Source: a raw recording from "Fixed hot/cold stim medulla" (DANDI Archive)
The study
The authors image larval zebrafish while the water flowing past them is warmed and cooled, and ask how medulla neurons represent hot and cold.

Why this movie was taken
It is one of many recordings; optical planes through the hindbrain were recorded one after another, each during its own run of the same temperature sequence. It was not chosen for what it shows and may be uneventful. One live larva (fish 95, 6 days post fertilisation, nac -/-; Elavl3-H2B:GCaMP6s), plane index 4, aimed at the medulla; neighbouring regions may be included. Each small spot is a neuronal nucleus, brighter when its neuron is active. Single grey panel, 0-1068 s, 171 frames, each a 6.3 s average of 15 raw frames; 0.893 µm per pixel. Brief events are blurred; speckle is photon noise. No motion or bleaching correction; focus can drift; the view may be rotated or mirrored. Approximate water temperature (°C): 24.7 to 32 s; cools to 18.6 by 79 s; 25.1 at 105-139 s; 31.1 at 163 s; 28.8 at 196 s; 33.7 at 218-229 s; 31.8 at 321 s; 18.5 at 417 s, held to 500 s; about 25 at 544-625 s; 32 at 667-731 s; 25.5 at 811 s; 24.2 at 872 s; 18.4 at 925 s, held to 972 s; 28.5 at 1010 s; 25.3 at 1052 s; 29.1 at 1068 s.

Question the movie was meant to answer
Does nuclear fluorescence change with water temperature in this plane, and if so, where and when?

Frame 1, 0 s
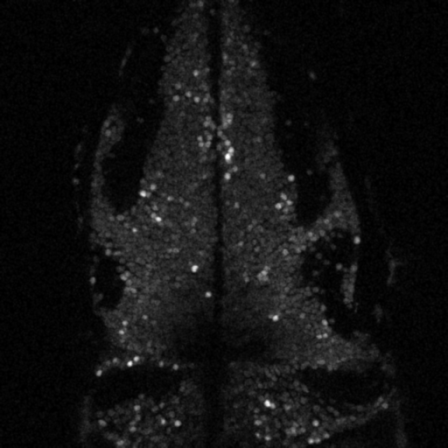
The hindbrain of this 6-day-old larva is sitting in water of about 24.7 °C, before the first cooling, so this frame gives the baseline. Its two halves are packed with neuronal nuclei on either side of a dark midline and narrow toward what is probably the spinal cord; at the broad opposite end, a gap separates them from more nuclei, probably rostral cerebellum or midbrain. The dark lateral pockets inside the brain are probably neuropil, where axons and dendrites meet and a nuclear sensor gives no signal.

When a neuron fires, calcium enters and spreads to the nucleus, where H2B-GCaMP6s brightens and then fades over seconds. In fish, trigeminal and other somatosensory neurons are known to carry temperature signals into the hindbrain, which helps convert them into swimming and turning. The coming temperature swings test whether neurons here follow cold, heat or the rate of change.

Most neurons are dim and similar, suggesting low activity. A minority stand out: a paramedian cluster in the narrower half, lateral groups on both sides, and scattered single cells. These may be tonically or spontaneously active, or may simply express more sensor; one frame cannot distinguish these, nor show any temperature tuning.

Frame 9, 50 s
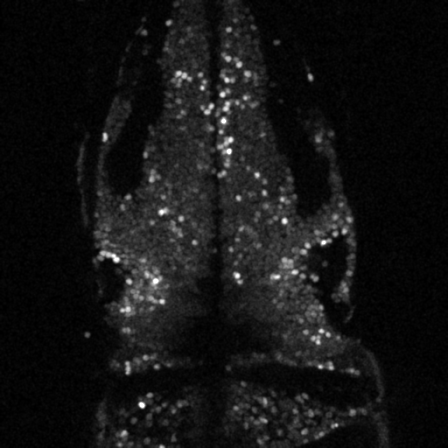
As the water cools from 32 s (to about 22 °C by now), groups of neurons in the lateral hindbrain become more active. Nuclei beside the lateral pockets in its broad half brighten on both sides from 31 to 50 s, most densely on one side, while many neighbours stay dim. Such selective recruitment fits cooling-driven excitation, perhaps relayed from trigeminal neurons, better than a general effect of temperature on the sensor. The paramedian column in the narrower half also strengthens, but some of its cells were already brightening before cooling, so spontaneous or movement-related activity could contribute. Other neurons between the midline and the lateral edges, bright since about 19 s, changed independently of cooling: several on one side had faded by 31 s, in still-steady water, so their activity is probably spontaneous.

The brain shifted in depth during the first 19 s, bringing different nuclei into the plane, so 25–31 s is a better baseline than the 0 s frame. One cooling ramp cannot separate sensitivity to cold from sensitivity to falling temperature; the hold and rewarming should help.

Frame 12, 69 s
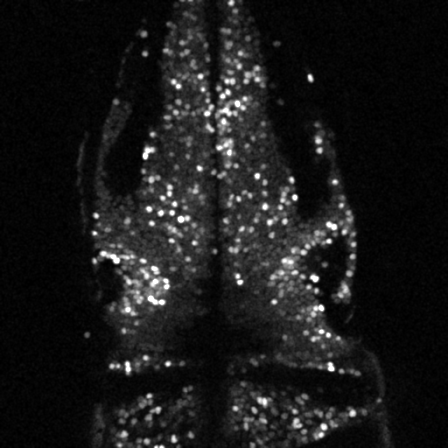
Cooling is now engaging a much larger population on both sides of the hindbrain, as the water drops from about 22 to 20 °C. Between 50 and 57 s, neurons partway between the midline and the lateral edges switch on, along with a small group at the lateral margin. More join by 63 and 69 s, and many of those already recruited stay bright or strengthen. The narrower half, probably caudal medulla, fills in with active nuclei over the same period, and nuclei across the rostral gap brighten too.

The staggered, cumulative recruitment suggests that neurons have different cold thresholds or integrate their input over different times, though slow nuclear calcium contributes to the build-up. Many neighbours remain dim and the brain outline holds still, so neither a depth shift nor a uniform thermal effect on the sensor readily explains it. Arousal or attempted swimming evoked by the cold could also spread activity this widely. Cold level and cooling rate remain inseparable here.

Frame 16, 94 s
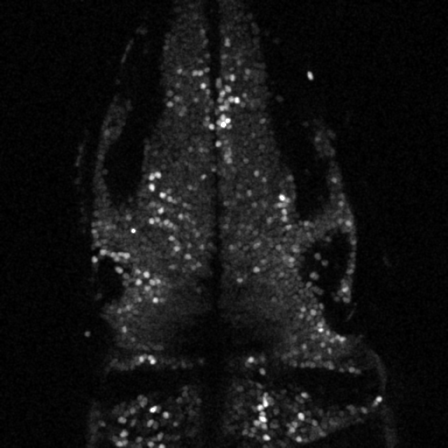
The cold-associated activity peaks near the end of cooling and then collapses as the water rewarms. Neurons across both sides stay strongly active through 75 and 82 s, around the 18.6 °C minimum, then fade by 88 s and much further by 94 s, when the water is probably about 22 °C. The same nuclei can be followed as they dim from 82 s, and the surrounding tissue stays visible, so loss of focus does not explain the decline. Between 75 and 82 s, however, a small depth shift swaps some nuclei, making single-cell comparisons across that step unsafe.

The loss of cold drive, active inhibition by warming, or an end to cold-evoked arousal could each cause this decline. The paramedian cluster and small lateral groups outlast the rest, through sustained firing or slow calcium clearance. No clear warming-activated hindbrain population has emerged. With no hold at this minimum, cold level and cooling rate remain inseparable; the later 18.5 °C hold is the better test.

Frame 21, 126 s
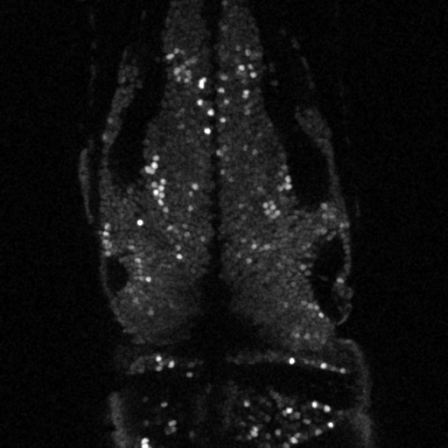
Cold-associated activity keeps draining as the water nears 25 °C. Between 94 and 101 s, while the same nuclei can still be followed, neurons beside the rostral lateral pocket on one side fade sharply, and most other groups also dim. The paramedian cluster and some lateral neurons hold on longer, consistent with sustained firing or slow nuclear calcium clearance.

From 107 s the brain moves progressively in depth, changing the tissue margins, the pockets and the nuclei in view. The thermal ramp may have shifted the mounting, or the larva may have moved. The bright lateral clusters on both sides and the chain of cells near the midline at 119–126 s are therefore probably largely different neurons coming into the plane, not a population switched on by warming. With the water steady near 25 °C, they may be tonically active or express more sensor. The 25–31 s baseline no longer applies cell by cell; this level needs its own, before heating resumes after 139 s.

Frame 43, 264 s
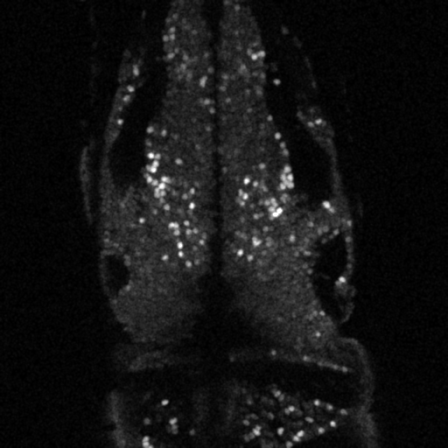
Heating recruits a second, distinct pattern of activity across both sides of the hindbrain and damps another. At 151 s, with the water at about 28 °C, neurons medial to the caudal pockets still broadly resemble their 25 °C baseline. By 157 s, near 29.6 °C and in a closely matching plane, many of them brighten on both sides. Over the same seconds the midline chain and its neighbours in the narrower half, already dimming at 151 s, lose more brightness: about two-thirds of the signals traceable there are clearly weaker than at 138 s, and hardly any are stronger. Opposite changes in one plane rule out a uniform thermal effect on the sensor. Heat-driven inhibition or loss of tonic drive would explain the dimming.

Between 163 and 207 s the brain moves in depth, so those frames largely show other neurons. By 214–220 s, near 33 °C, the tissue is back close to its 126 s level, and neurons along the lateral edges and partway to the midline are much brighter. Lateral clusters already visible at 126 s strengthen too, so their baseline brightness did not rule out heat sensitivity.

Much of this persists at 264 s, in water still near 33 °C but no longer warming. That favours sensitivity to heat level over warming rate, although lasting arousal or motor activity could contribute. The 239 s frame is depth-shifted, so its differences are unsafe.

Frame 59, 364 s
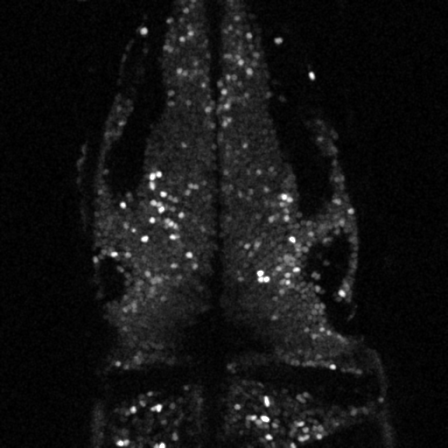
The heat-associated activity holds while the water stays hot, then begins to change as rapid cooling starts. From 283 to 314 s, in water near 32–33 °C that is slowly cooling, neurons beside the caudal pockets and partway to the midline stay active on both sides. This strengthens the case for sensitivity to heat level rather than warming rate, although sustained arousal remains possible. By 333–346 s, at roughly 30–28 °C, some of these neurons dim on both sides while others hold or strengthen, so falling heat has not yet silenced the group.

A compact trio medial to one rostral pocket appears around 333 s and strengthens through 346 and 364 s; its cells can be followed through this rise. More active nuclei also appear in the narrower half. The water is still about 26 °C at 364 s, so true recruitment here would favour sensitivity to falling temperature over absolute cold. However, the changing margins and pockets show a depth shift that is clear by 346 s and larger at 364 s. That shift could bring the trio more fully into the plane, and many other gains and losses may reflect different neurons.

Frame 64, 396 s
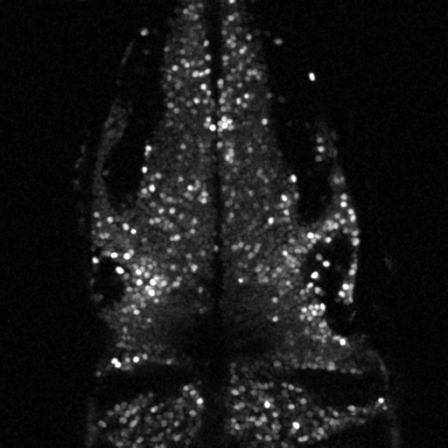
Cooling is again recruiting a broad population on both sides of the hindbrain, as the water falls from about 26 to 21 °C. Neurons beside the rostral pockets start brightening by 371–377 s. Between 383 and 396 s they strengthen, alongside the paramedian cluster, cells on the edges of the caudal pockets and many nuclei in the narrower half. Tissue margins hold fairly steady over that later stretch, so most of this gain is probably real activity.

The water has been cooling at roughly the same rate since 321 s, yet broad recruitment came only near 24–22 °C, close to where it appeared in the first cooling. That favours cold level over falling temperature, though slow integration or arousal remains possible. Because the plane moved until about 371 s, the earlier part of the ramp sampled other neurons, so a faster response in these cells could have been missed.

The trio medial to one rostral pocket behaves differently: it is strongest from 364 to 377 s, at about 26–24 °C, then fades by 390–396 s as the water passes 22 °C. Its cells remain largely traceable through the small depth shift at 383 s, so much of the loss is probably real. They may respond to mild cooling from warmth, adapt, or be inhibited by stronger cold.

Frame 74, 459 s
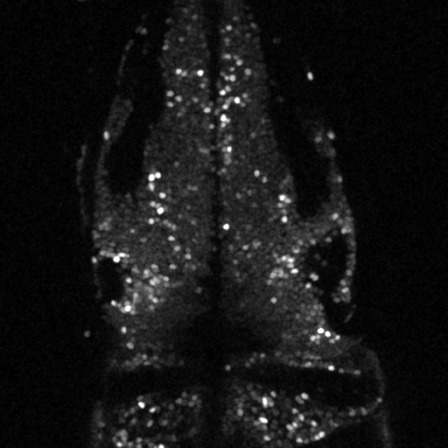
The broad cold response does not hold at full strength once the water stops cooling. Neurons beside the rostral pockets and through the narrower half are most active at 408–415 s, as the water reaches 18.5 °C. Many are dimmer by 427 s, and the dense group beside one rostral pocket keeps fading to 459 s, although the water stays cold. This suggests that many neurons adapt, or need falling temperature as well as a low level, so it tempers my 396 s preference for cold level alone. Waning arousal or swimming effort could also contribute.

The decline is partly confounded: changing margins and pockets show a depth shift, clear by 440 s and continuing to 459 s. The active column beside one caudal pocket at 440 s is therefore probably largely new to the plane. That column and a smaller group on the opposite side stay bright from 440 to 459 s, which would fit sustained cold coding, but tonic activity could look the same. Rewarming after 500 s should help separate these.

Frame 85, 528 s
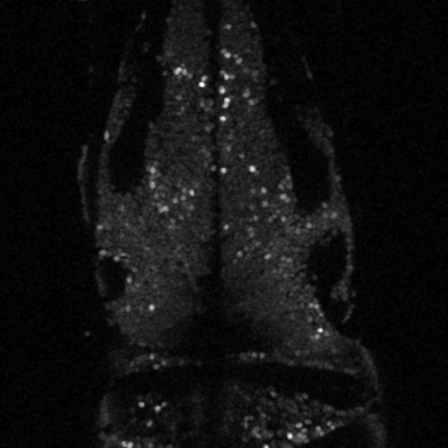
Many neurons keep responding throughout the cold hold, then lose activity quickly as rewarming starts. From 471 to 503 s, in steady 18.5 °C water, groups beside both rostral pockets and the paramedian chain stay bright. Falling temperature cannot be driving them directly by then, so a sustained cold-level signal is likely, although prolonged arousal or swimming effort remains possible. Adaptation therefore does not apply to the whole population. The column beside one caudal pocket, which I suggested at 459 s might carry sustained cold coding, is much dimmer by 471 s, though a small depth shift could explain that.

By 515 s, at probably about 20–21 °C, the same rostral groups have faded on both sides while their surroundings still match 503 s, so loss of cold drive or active inhibition by warming is plausible. By 528 s most have faded further, with some paramedian neurons outlasting them, but altered pockets and nuclei reveal another depth shift, making those last losses and the newly visible cells uncertain.

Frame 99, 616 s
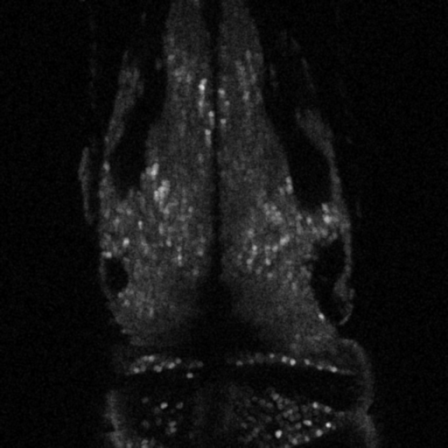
With the water back near 25 °C from 544 s, the broad cold response stays off, and a smaller set of neurons remains active beside the caudal pockets on both sides and near the midline. Depth shifts at 540–572 s and by 603 s prevent cell-by-cell comparison with the cold hold. Between 559 and 584 s, though, a neuron near the midline flares, dims and flares again among neighbours that can still be followed, so some activity is probably spontaneous rather than thermal.

At 616 s the larva probably makes a swimming attempt or struggle: medullary nuclei smear along the body axis, while more rostral ones stay rounder, as if the tail tugged on the caudal brain. Many neurons between the caudal and rostral pockets look brighter on both sides. This fits motor-related or arousal activity without a temperature change, giving weight to that alternative for earlier broad responses, but motion could also have brought other nuclei into the plane.

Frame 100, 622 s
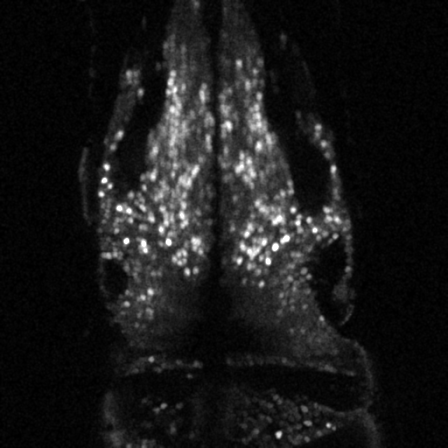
Neurons throughout the medulla, as far forward as the rostral pockets, become strongly active together, with the water still near 25 °C and heating not yet due. In one 6 s step after the probable struggle began at 616 s, nuclei light up in long columns along the narrower half, between the caudal and rostral pockets, and along the outer rims of the caudal pockets, on both sides. Many medullary nuclei are still drawn out along the body axis, so the larva is probably still moving. Average fluorescence over the medulla nevertheless roughly doubles. In-plane smearing only spreads light and could not raise that average, so most of the gain is probably real calcium entry, although some nuclei may also have moved through the plane.

Swim commands, sensory feedback from the movement and arousal could all contribute. The recruitment is regional: neurons near the rostral hindbrain midline stay dim and do not brighten at all on average, so this is not a general brightening of the sensor. Activity this broad without a temperature change strengthens the motor or arousal alternative for the earlier cold and heat responses, and it will contaminate the start of the coming heating.

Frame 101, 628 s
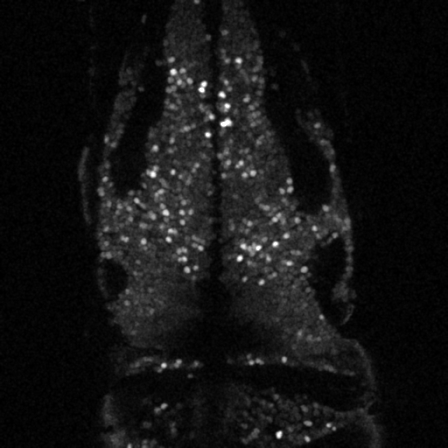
The burst of activity around the probable struggle collapses within one 6 s step, across both sides of the medulla. The columns in the narrower half and the cells on the outer rims of the caudal pockets fade most, while a scattered set between the caudal and rostral pockets stays bright at matching positions, some dimmer than before. The water has barely left 25 °C, so warming is unlikely to be the cause; the end of motor or arousal drive is plausible.

About 70% of the extra medullary fluorescence is lost in this step. H2B-GCaMP6s decays over about 3.5–4.1 s in zebrafish larvae (PMC8154985), so ordinary calcium clearance after firing stops can account for most of it. Nuclei are round again and the paramedian cells reappear brightly on both sides of the midline, so tissue movement has ended and a small return of the plane may add to the change. Drive therefore probably stopped almost as soon as the movement did, which fits a brief motor or arousal signal better than a lasting change of state.

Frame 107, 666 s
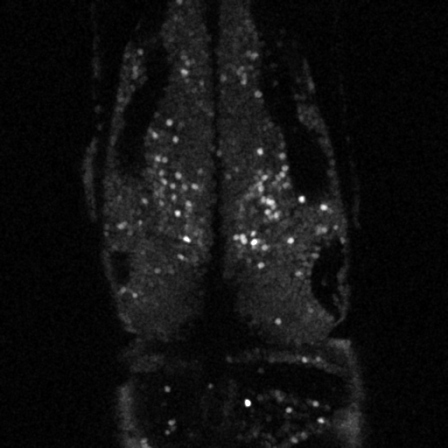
Two processes overlap here: activity from the probable struggle drains away, then heating begins to recruit neurons on both sides. Between 628 and 635 s many cells between the pockets and in the narrower half fade while margins and nuclei hold their places, completing the calcium decay.

By 641 s, near 28 °C, the medulla is quiet apart from the paramedian cells and small lateral clusters. From 647 to 653 s, at roughly 29–30 °C, neurons medial to both caudal pockets modestly brighten in nearly the same plane. This matches the first heating, where the same region switched on at 157 s near 29.6 °C, and suggests a heat threshold above about 28 °C, although warming rate could contribute. Meanwhile the paramedian chain and its neighbours in the narrower half keep dimming: nearly two-thirds of the signals traceable there are clearly weaker at 653 than at 641 s. Calcium left from the burst should have cleared by then, so heat-driven inhibition or loss of tonic drive is more likely, repeating the pattern at 157 s. Nuclei at the caudal end look slightly drawn out at 653 s, so movement may contribute.

The much stronger clusters at 660–666 s fit growing heat drive, but altered pockets and rostral margins show a large depth shift, so many cells are probably new to the plane.

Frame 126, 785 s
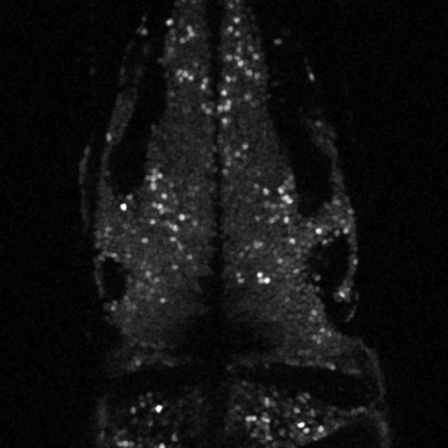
The heat-associated population stays active throughout the hold near 32 °C, while neurons in the narrower half switch back on as soon as the water starts to cool. From 666 to 685 s, with most nuclei still matching, neurons medial to the caudal pockets and partway to the midline largely keep their activity on both sides, although a few fade. Depth drift has changed many of the cells by 704 s, but the same regions remain active to 729 s. This again favours heat level over warming rate, with arousal still possible.

Paramedian neurons and others in the narrower half are stable from 716 to 729 s, then brighten by 735 and 741 s, with the water only just below 32 °C and falling. By 748 s, near 31 °C, about half of the signals traceable there are clearly stronger and few are weaker. The plane barely moves between these frames, so this is probably real activity. These neurons dimmed below 30 °C on warming but recover above 30 °C on cooling, so they follow the direction of change more than a fixed temperature. Release from heat-driven inhibition, or excitation by falling temperature, would fit.

The heat groups persist at 748 s and look sparser by 785 s, in water of about 28 °C, but by then the plane has moved, so some of those losses may be different neurons.

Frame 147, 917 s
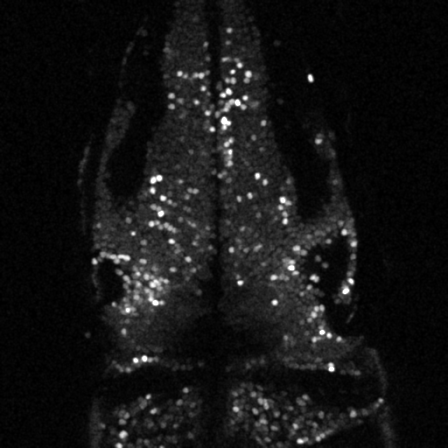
A third cooling ramp brings the broad cold response back, with a cleaner onset. From 804 to 854 s, as the water settles toward 25 °C, neurons medial to the caudal pockets fade and the medulla quietens. By 892 s, near 22 °C, groups beside both rostral pockets and a paramedian chain have switched on in a plane closely matching 873 s. By 917 s, near 19 °C, they are much stronger, most densely on one side as in the first cooling. This repeatability favours temperature drive, though cold level, falling temperature and arousal remain entangled.

Many cells medial to one caudal pocket match between 804, 854 and 917 s: they dim as the water settles and clearly rebrighten in the cold. They lie in the same region as the heat-associated group, but the hot frames were taken at another depth, so this does not show that single neurons respond to both extremes.

The trio medial to one rostral pocket, seen at 364 s, returns: its cells brighten as the water cools below 29 °C, peak at 804 s near 26 °C, and fade by 854 s as cooling slows. Most can be traced throughout the fade, and they stay dim at 892 s as the water cools again from 24 °C. Two repeats make a transient response to mild cooling from warmth more likely than a chance depth shift.

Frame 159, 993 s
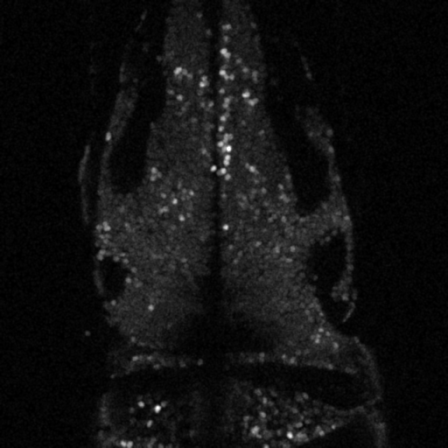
The third cold response peaks as the water reaches its minimum, partly adapts during the hold, and collapses on rewarming. Neurons beside the rostral pockets and medial to the caudal pockets are strongest at 930 s. By 942–955 s, in steady 18.4 °C water, some of those medial to the caudal pockets dim, while many matching neighbours stay bright to 967 s. This cleaner comparison supports a mixed population: some neurons adapt or need falling temperature, while others probably signal sustained cold. Waning arousal could mimic the former.

By 980 s, near 20–21 °C, both groups are fading on both sides with many nuclei still traceable, fitting loss of cold drive or inhibition by warming. At 993 s, near 24 °C, they are almost silent, but changed pockets and lost nuclei show a depth shift that exaggerates the drop.

A paramedian chain outlasts the rest, as in the earlier rewarmings. Several of its cells appeared or brightened between 955 and 967 s, before warming, through delayed recruitment or a small depth drift, so slow calcium clearance alone may not explain their persistence.

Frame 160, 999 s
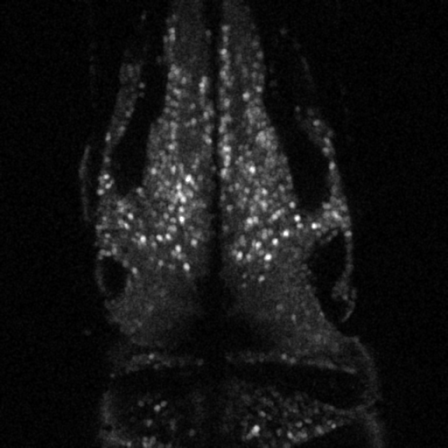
Neurons on both sides of the medulla become active together within one 6 s step, just after the cold response had collapsed. They form columns through the narrower half, line the outer rims of the caudal pockets and fill oblique rows between the caudal and rostral pockets. The water is rising quickly but is only about 25 °C, below the roughly 29–30 °C at which heating recruited neurons before. Somewhat slower warming at 79–105 s and up to 151 s brought no such burst, so a simple response to warming rate is a weak explanation.

The pattern closely resembles the 622 s burst, and many nuclei in the narrower half are drawn out along the body axis, as they were then. A swim attempt or struggle, perhaps triggered by the rapid rewarming from cold, is therefore more likely. Average fluorescence over the medulla rises by about 70%, which in-plane smearing cannot produce, so much of the gain is probably real activity. Rostral hindbrain neurons near the midline stay dim, arguing against uniform sensor brightening, but several isolated bright nuclei vanish, so a depth shift probably contributes. How quickly this fades should help separate a burst from sustained heat drive.

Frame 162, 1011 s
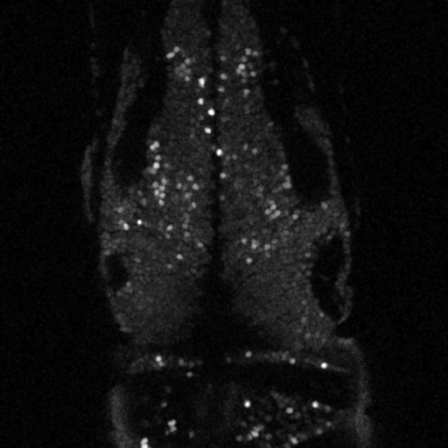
The broad burst lasts about two frames and then collapses on both sides of the medulla, although the water is still warming to about 28.5 °C, which argues against a sustained heat response. At 1005 s neurons in the narrower half and on the outer rims of the caudal pockets are already fading, while groups between the caudal and rostral pockets stay bright or strengthen, especially on one side. By 1011 s most are dim, and average medullary fluorescence is back to its level before the burst. Changed pockets and margins show a depth shift that exaggerates the loss of single nuclei.

Medullary nuclei are round again by 1005 s, so the probable movement ended while much of the activity remained. This repeats the 616–628 s sequence and makes a swim attempt or struggle more likely, with drive lasting somewhat longer this time.

Paramedian neurons brighten as the rest fade, some at matching positions from 1005 s, so recovery from inhibition or return to the plane is plausible. Clusters medial to the caudal pockets could be early heat recruitment, but may be newly in view.

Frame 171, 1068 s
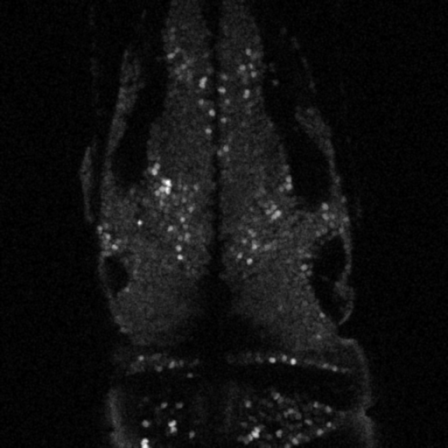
The narrower half and the paramedian chain are active as the water cools to about 25 °C, then dim as it rewarms to 29.1 °C. The plane moves at 1011–1018 s and back by 1055 s, so differences across those steps are unsafe, including the apparent strengthening of neurons beside one caudal pocket by 1055 s. Between 1055 and 1068 s, however, most nuclei match, and about half of the traceable signals in the narrower half become clearly weaker while few strengthen. This is the third warming in which these neurons dim at matching positions, after 138–157 and 641–653 s, so heat-driven inhibition or loss of tonic drive is likely, although slight movement may contribute.

By 1068 s a few cells in a compact cluster beside one caudal pocket have brightened, while its counterpart across the midline changes little. At about 29 °C this could be the start of the heat recruitment seen near 29–30 °C before, but the change is small and spontaneous activity is possible.

Over the whole run, nuclear activity does change with temperature: most reliably with cold, in three bilateral responses; also with heat, in a smaller population medial to the caudal pockets, while caudal paramedian neurons dim. Motor or arousal bursts overlap with some of these changes.

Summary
Temperature signals, in fish known to reach the hindbrain through trigeminal and other somatosensory neurons, probably help shape swimming here. When neurons fire, calcium reaches their nuclei and brightens H2B-GCaMP6s, which fades over seconds. Cooling recruited broad bilateral groups beside the rostral pockets, along the midline and through the narrower half three times (31–82, 371–415 and by 892–930 s), mostly below about 24 °C. Some neurons dimmed during the 18.5 °C holds, while others stayed active to 503 and 967 s; rewarming then quietened most. Heating engaged a smaller population medial to the caudal pockets and partway to the midline, from 157 and 647–653 s near 29–30 °C, which persisted in hot, barely changing water. As it switched on, paramedian neurons and others in the narrower half dimmed, then recovered as soon as cooling began at 735 s. Two brief medullary bursts (616–628 and 999–1011 s) came with drawn-out nuclei, so probably accompanied struggles. The plane drifted in depth with the temperature, so hot and cold frames mostly show different neurons.

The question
The movie answers partly: yes, nuclear fluorescence changes with temperature, on both sides of the medulla and more rostral hindbrain. The cold response is clearest: onset at 873–892 s, near 22 °C, and activity late in both holds, far above 25 °C baselines from closely matching planes, with loss by 980 s on rewarming. It also recurs in two other planes of this larva and in one other larva. The heat response is supported by two onsets in matching planes, at 151–157 and 647–653 s. Neurons still active at 503 and 967 s suggest cold-level coding; those dimming at 942–955 s suggest adaptation or rate sensitivity. The movie cannot exclude arousal or swimming, and cannot say whether single neurons respond to both heat and cold, because no hot and cold frames match well enough in depth.

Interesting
1. Paramedian and other narrower-half neurons dim on warming at 138–157, 641–653 and 1055–1068 s, in closely matching planes, and rebrighten from 735 s, when the water has cooled only just below 32 °C. They may be inhibited by warming and released by cooling, following direction more than level. I am moderately confident; slight movement of the caudal brain is the main alternative. Repeated heat steps with volumetric imaging, then blocking inhibition, would test this.

2. The 999 s burst came during rapid rewarming from cold. Two other planes of this larva show a similar burst at about 992 s, one just after its nuclei were drawn out, but one other larva does not; the 622 s burst had no such counterpart. Rewarming may therefore trigger a struggle in some animals; moderate confidence, as no movement was recorded. Recording tail motor nerves in paralysed larvae while varying the rewarming rate would separate motor drive from thermal signals.

3. A trio of neurons medial to one rostral pocket brightened during cooling from heat, peaked at about 26–24 °C (364–377 and 804 s), and faded afterwards. The same cells can be traced both times, and they stayed dim when cooling began from 24 °C. They may signal mild cooling from warmth; moderate confidence, because depth drift accompanies their rise. Slow ramps and small steps from several starting temperatures, with depth correction, would test it.

